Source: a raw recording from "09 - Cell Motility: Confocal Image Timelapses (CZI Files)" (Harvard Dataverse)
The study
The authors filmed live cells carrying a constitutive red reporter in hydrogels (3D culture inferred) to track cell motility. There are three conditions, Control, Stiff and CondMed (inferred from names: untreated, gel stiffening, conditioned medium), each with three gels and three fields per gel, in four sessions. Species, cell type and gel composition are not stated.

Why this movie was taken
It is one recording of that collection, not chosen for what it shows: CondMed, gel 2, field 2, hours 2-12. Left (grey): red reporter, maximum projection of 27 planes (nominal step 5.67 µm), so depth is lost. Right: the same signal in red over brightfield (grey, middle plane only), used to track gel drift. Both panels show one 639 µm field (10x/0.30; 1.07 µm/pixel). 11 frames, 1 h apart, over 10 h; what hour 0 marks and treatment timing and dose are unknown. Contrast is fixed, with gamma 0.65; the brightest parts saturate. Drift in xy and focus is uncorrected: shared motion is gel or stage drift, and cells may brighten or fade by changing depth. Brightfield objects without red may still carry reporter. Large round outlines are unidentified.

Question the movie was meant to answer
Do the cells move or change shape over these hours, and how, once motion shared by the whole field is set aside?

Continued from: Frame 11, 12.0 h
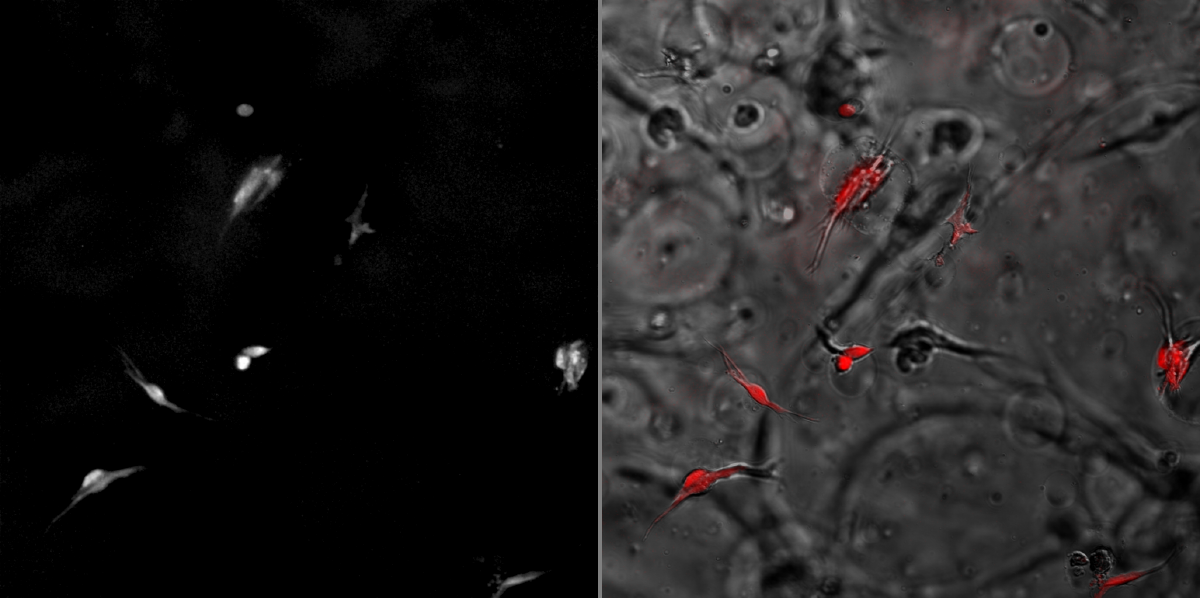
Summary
The labelled cells behave like anchored, mesenchymal-like cells that work their matrix from fixed poles. In other 3D cultures, actin pushes out such processes, integrin adhesions hold them and myosin pulls; here the step that should advance the body rarely follows. The compact pair of lobes, more likely two touching cells than one, is the most active. Its lower lobe has a process out at 2-4 h, 6-7 h and 9 h, and is blunt at 5, 8 and 10-12 h. Adhesion probably fails each time, as when contraction exceeds what adhesions in a pliable matrix can bear [PMC4643399].

The broad cell goes through one slower cycle: in brightfield its long lower process shortens by about 12 µm from 4 to 6 h and regrows by 8 h. The lower-left spindle shortens its tail by 4 h, regrows it by 9-10 h, and flattens then regathers its bulge. The neighbouring spindle's middle rounds up steadily, from about 9 to 15 µm wide by 11 h, as its arms thin, then partly reverses at 12 h.

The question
Partly answered. The labelled cells change shape, but none clearly travels: after removing shared drift of about 9 µm, cell bodies stay within roughly 7 µm of where they began. The 2, 5, 7, 10 and 12 h frames show the compact pair branched, blunt, extended, blunt and then split into a rounded lobe and a pointed one, differences drift cannot produce. The spindles' bulges change between nearly fixed poles, less securely because rotation or depth could mimic this. Movement in depth is invisible in the projection, thin tips may fall below detection, and hourly frames miss faster cycles. Labelled cells in two control fields also keep their places, and round outlines appear in a control gel too, so neither is special to conditioned medium; two fields cannot settle its effect.

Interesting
First, the compact pair probes three times from the same pole, at uneven intervals of about two to four hours, then stops and rounds up. This could mean a persistent polarity site lacking firm adhesion. I am sure of the cycles, but they are not a rhythm. Five-minute imaging with actin and adhesion reporters, plus myosin inhibition, would test it.

Second, unlabelled cells may be the more motile ones. A dark process above the compact pair advances about 30 µm between 7 and 9 h to a small round object beside them and stays there. A dark body near the lower right slides off a round outline from 5 h and ends some 30 µm away, and another inside an upper-left outline shifts about as far. The branched neighbour's arm toward the pair thins by 11-12 h, so that cell is not a wholly fixed reference. Confidence is moderate for the process and low for the bodies, which lie out of focus and may be seen through curved, lens-like objects. A membrane dye and full z-stacks would decide.

Third, the compact pair, the broad cell and the right-edge cell appear to lie against round outlines, and the pair's probes end near such a rim, perhaps gripping stiffer or adhesive surfaces. Overlap in projection is possible, so confidence is low. Identify the outlines by staining, then map contacts in 3D.

